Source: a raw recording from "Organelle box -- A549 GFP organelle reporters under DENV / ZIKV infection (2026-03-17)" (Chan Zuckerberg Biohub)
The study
Live A549 human lung adenocarcinoma cells, each well carrying one GFP-tagged organelle marker (NPM1, H2BC21, ACTB, SLC3A2 or G3BP1), were imaged in 3D every 6 h on a spinning-disk confocal under Dengue virus, Zika virus or no infection (two uninfected replicate wells).

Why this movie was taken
It is one of 9 Dengue fields with the ACTB marker (well C3), in a collection that also has 8 Zika fields and 18 uninfected fields with this marker. It was not chosen for what it shows and may be uneventful. Left panel: GFP-tagged ACTB, marking the actin cytoskeleton, as a maximum projection that may not span the cells' whole depth, gamma 0.7, with the brightest parts possibly saturated. Right panel: label-free phase reconstructed from brightfield, one plane, same field. 0.353 µm per pixel. Five frames, at 0, 6, 12, 18 and 24 h after the first frame; filming began a few hours after virus was added, dose not given. No channel reports which cells are infected. Cells can move, divide or detach unseen between frames. No correction for bleaching, drift or focus was added.

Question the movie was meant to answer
Do the GFP-actin signal, cell shape and cell number change over 24 h in a Dengue-exposed well, and how does this compare with uninfected and Zika wells?

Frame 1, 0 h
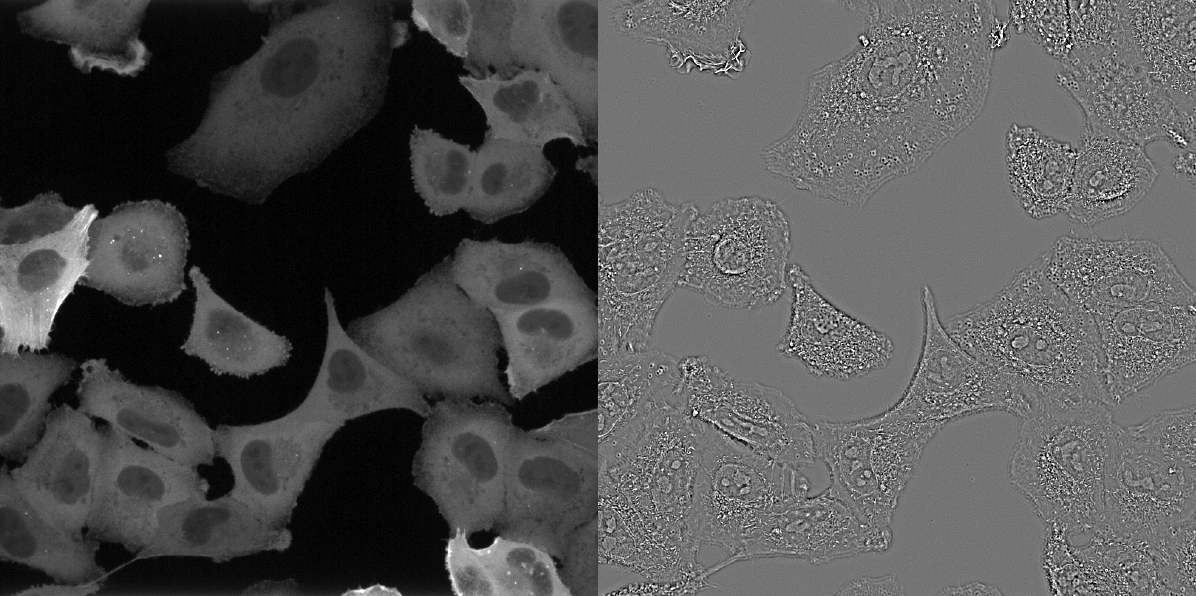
These A549 lung carcinoma cells hold their shape and crawl by cycling actin between soluble monomers and filaments: branched networks push out lamellipodia and ruffles, while myosin-bearing bundles pull on adhesions. Dengue enters such cells by endocytosis and replicates on ER membranes, with progeny generally released from about half a day to a day later. The experiment asks whether that burden changes actin, cell shape or cell survival. GFP-ACTB reports actin, not infection, so no cell here can be called infected.

A few hours after virus addition, the population looks healthy and adherent. Cells lie flat in loose islands with open substrate between them, and label-free phase shows intact nuclei with nucleoli and granular, organelle-rich cytoplasm; none is clearly rounded for mitosis or dying. In most cells GFP-actin is diffuse and weaker in the nucleus, suggesting a large soluble pool, with short spikes or ruffles along free edges. One much brighter cell carries parallel stress fibres ending in pointed, apparently anchored margins, so it is probably under tension. Its brightness may partly reflect higher expression, since levels vary widely between cells. Small puncta in a few cells could be endosome-associated actin or tagged-protein aggregates. This is the baseline, though not a pre-infection one.

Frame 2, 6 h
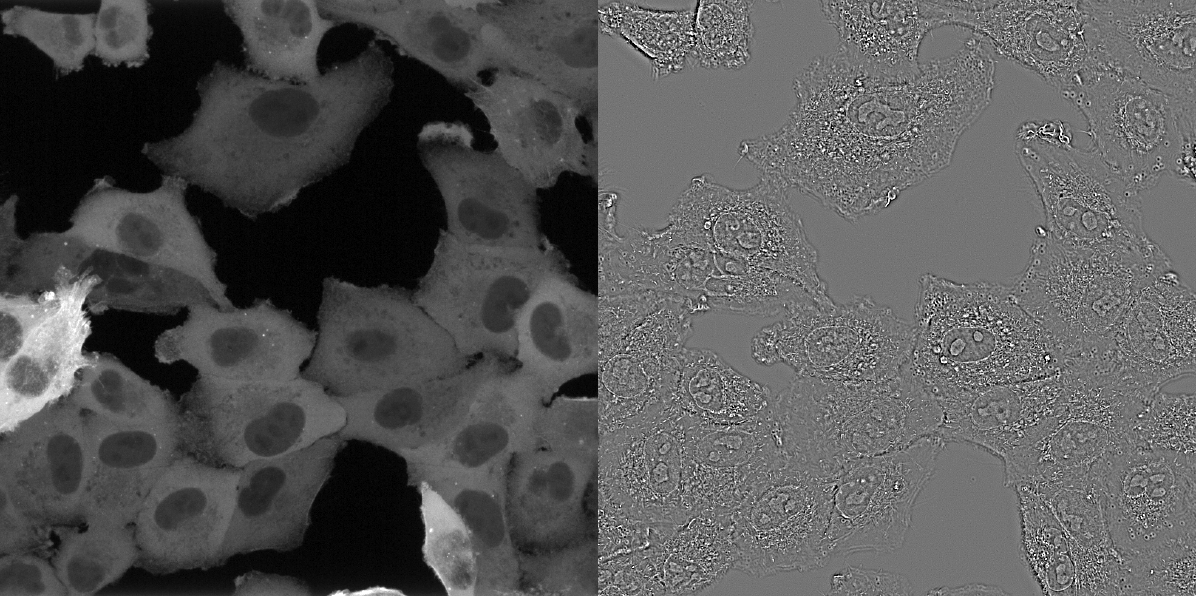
The cells are spreading, crawling and rebuilding contacts, so the islands have become more continuous. The small cell that stood alone at 0 h is no longer isolated. A cell in about its place, probably the same one, now abuts its neighbours and pushes a rounded, ruffled lobe into the remaining gap; GFP-actin there is no stronger than in the cell body, probably because the lobe is thin. Another cell, toward the right, carries a ruffled front brighter than its own cytoplasm that also stands out in phase, as expected of Arp2/3-driven branched actin. The long tapered process in mid-field is gone, probably retracted by myosin, though six-hour gaps leave some identities uncertain.

The bright cell has replaced its straight stress fibres and smooth concave margins with a ragged, spiky edge, suggesting that it has released and remade adhesions. Two nuclei now lie within this bright area, which could mean division, a binucleate cell or a bright neighbour moving in. Elsewhere GFP-actin stays diffuse, with no widespread rounding or loss. Ordinary motility explains these changes, so none points specifically to Dengue.

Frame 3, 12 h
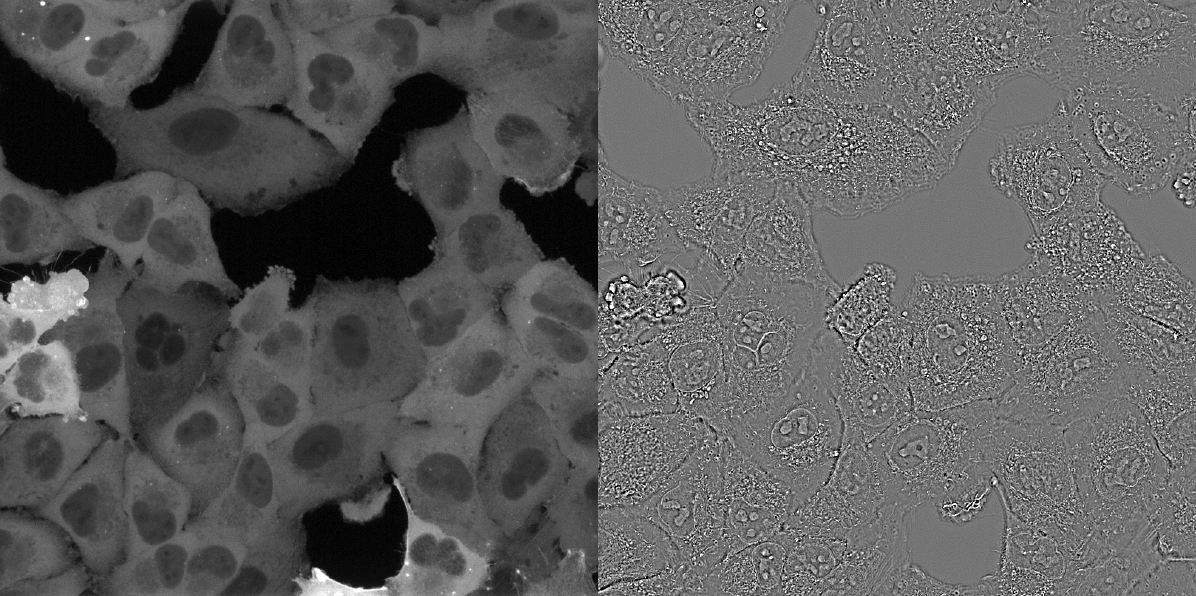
The population keeps filling open substrate through spreading, migration and probably division. More nuclei now occupy the field, though cells entering from outside could contribute. The large upper cell has joined its neighbours, and the dim multinucleate or lobed-nucleus cell, already so at 6 h, has flattened across a former gap. Just above it, two nuclei lie side by side where one was seen, suggesting recent division or binucleation. A bright ruffle advances into the lower gap.

The bright patch now clearly includes more than one cell. One has become compact, waisted and blebbed, is highly refractile in phase and shows no distinct nucleus. Blebs form where pressure from actomyosin contraction pushes membrane off a weakened cortex. The waist fits cytokinesis, and thin fibres nearby may be retraction fibres left as it rounded. Early apoptosis is also possible, although uninfected wells of this experiment contain similarly compact, blebbed cells, sometimes in pairs.

A second compact cell, thick-edged in phase but with a nucleus still visible, sits beside the mid-field gap and ends in a cap of small knobbly protrusions. It may be re-spreading or newly crowded. Most cells remain flat with diffuse GFP-actin, so there is no population-wide collapse, and neither compact cell can be attributed to Dengue.

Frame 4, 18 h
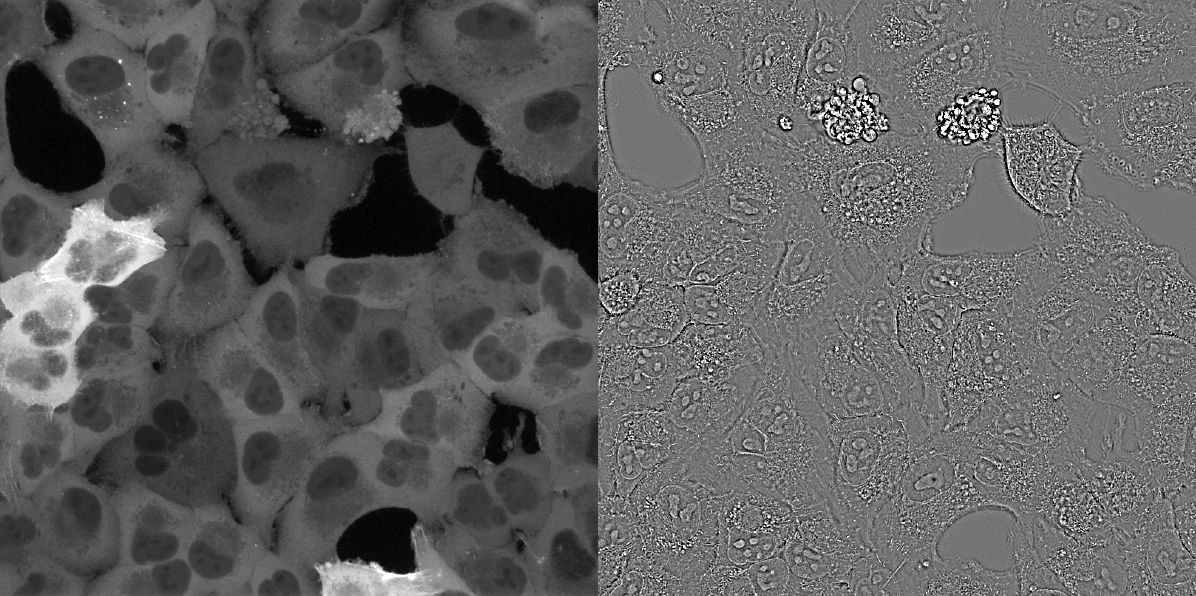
The blebbing bright cell from 12 h probably survived at least in part. A well-spread GFP-actin-bright cell now lies beside its site, with stress fibres drawn to pointed margins and two nuclei or nuclear lobes. A smaller compact, refractile body still sits at the field edge within the bright group, where one end of the waisted cell had been. Division with one daughter re-adhering ahead of the other would fit, but so would a neighbour moving in beside a cell that is still rounded; the switch went unseen.

Between the upper gaps stands another compact cell, thick and angular in phase, with no nuclear shadow in GFP-actin. The same form appears in uninfected wells, and it could be entering mitosis, when nuclear envelope breakdown lets actin mix through the cell, or just be too thick for the nucleus to show.

Near those gaps, two highly refractile clusters of small vesicles with no clear nucleus are probably dying cells. In late apoptosis, caspase-activated ROCK1 drives actomyosin contraction that breaks up the cell. They may have arisen there or drifted in. Surface blebs alone would not prove death, because heavily blebbed cells in uninfected wells can keep a nucleus and later spread.

Elsewhere, cells keep closing gaps and packing together, with mostly diffuse GFP-actin, so probable death remains local and cannot be assigned to infection.

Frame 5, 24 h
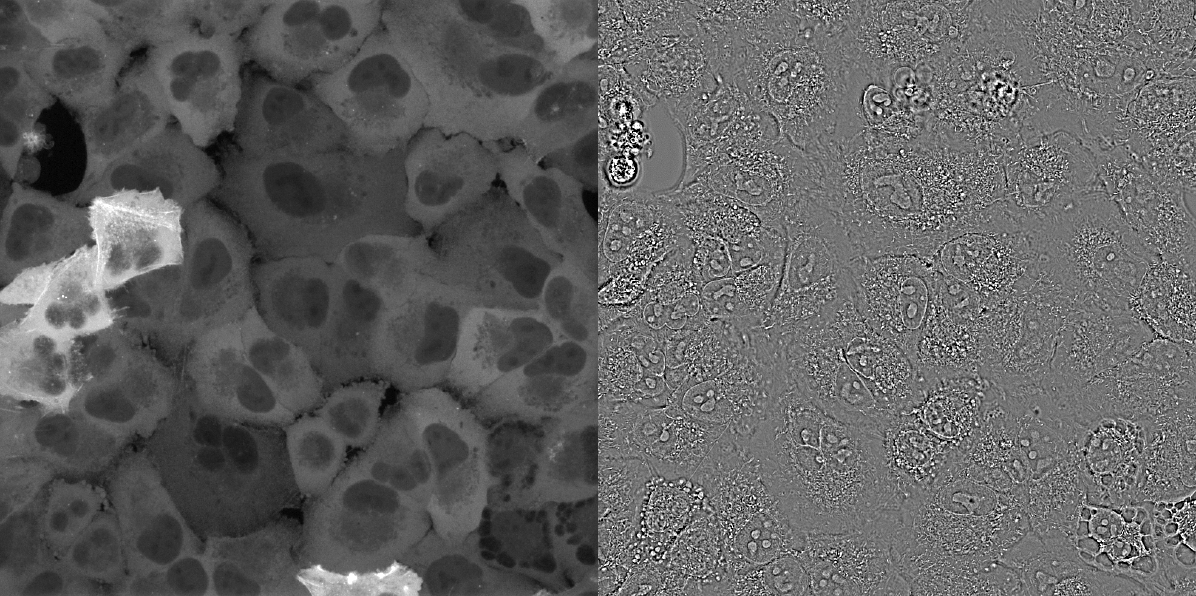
The sheet is approaching confluence: cells bordering the upper gaps have spread and slid together, leaving only slits and a shrunken opening at the left. The compact cell that spanned those gaps without a clear nuclear shadow has probably flattened, since a cell there now shows a lobed nucleus. The compact body at the edge of the bright group has also gone; a flat, elongated bright cell lies there, so it probably spread too. Two small neighbours in mid-field could be recent daughters, though no division was caught.

The two vesicle clusters have dwindled to blurred refractile remnants with little GFP-actin above intact neighbours, consistent with leakage, detachment or engulfment, though part of the fading could be lifting out of focus. Another cluster sits in the left gap, newly dead or drifted debris.

At lower right, clear vacuoles that exclude GFP-actin crowd three neighbouring cells, up to about 5 µm across in two and smaller in the third. Nuclei with nucleoli remain visible in at least two, so they are not apoptotic fragments. Swollen endolysosomes or ER could produce this. In other cells Zika causes ER-derived vacuoles [PMC6971992]; here infection or other stress remains a guess.

Over 24 h the population grew denser, with mostly diffuse actin.

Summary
A549 cells spread by pushing actin networks forward at free edges and pull on adhesions with contractile bundles, drawing on a large soluble actin pool. At 0 h they formed loose islands with mostly diffuse GFP-ACTB, edge spikes and ruffles, while a few brighter cells showed fibres. By 6 to 12 h they had crawled, remade contacts and narrowed the gaps. One bright cell was blebbed and waisted at 12 h; at 18 h a spread bright cell and a smaller compact body lay there, and by 24 h only spread bright cells, favouring rounding, perhaps division, and re-adhesion over death, though neither was seen. At 18 h two vesicle clusters near the upper gaps were probably apoptotic cells; by 24 h only blurred remnants lay there, and another cluster occupied the left gap. Cells then covered nearly all the field, up from about 60%, and nuclei had about doubled by eye (roughly 25 to 50), from proliferation, immigration or both. Clear vacuoles at 24 h occupied three neighbours at lower right.

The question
In this Dengue-exposed field cell number rose, cells went from free-edged to packed, and GFP-actin stayed diffuse, with no general collapse, rounding or gain of stress fibres. Three uninfected fields filled in similarly (about 43-57% to 84-95% covered; nuclei about doubled in the one counted), as did one Zika field (65 to 86%) and a second Dengue field (58 to 79%). Median GFP in covered area barely changed here or in the uninfected fields, and fell by about a fifth in the Zika field and a tenth in the other Dengue field. Few fields, unmarked infection, no pre-infection frame and uncorrected focus and bleaching prevent assigning that to virus. Uninfected fields also held blebbed cells and refractile clusters, so this field shows no clear Dengue effect on actin, growth or death.

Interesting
1. Vacuolated neighbours (24 h). Vacuoles exclude GFP-actin and are sharp in phase. Comparable large vacuoles appeared in several cells of the Zika field at 18 and 24 h, but none was found by eye in the three uninfected fields or the other Dengue field. That makes a viral cause more plausible, as Zika swells ER in other cells [PMC6971992], but a few cells in one Dengue field are weak evidence; endolysosomes or macropinosomes also fit. Test with ER and LAMP1 markers plus Dengue NS3 or dsRNA staining, counting vacuoles blind in every field.

2. Indented or lobed nuclei, some beside mottled juxtanuclear cytoplasm (clearest at 18 and 24 h). Flavivirus replication membranes gather near the nucleus [PMC10754076], but lobed nuclei were already present at 0 h and are common in uninfected fields, so this is probably a trait of these cells. I am sure of the appearance and doubt a viral cause. Score nuclear shape blind across conditions, with dsRNA and Golgi staining.

3. GFP-bright cells with conspicuous fibres (0, 18 and 24 h). The left bright group grows, suggesting a clone inheriting high expression; one uninfected field has a similar growing bright group, so infection is not needed. A dim cell there also shows stress fibres, so high tagged actin is not required for them, though it might promote them or reveal them. Lineage is guesswork; test with frequent imaging and phalloidin on cells sorted by GFP level.

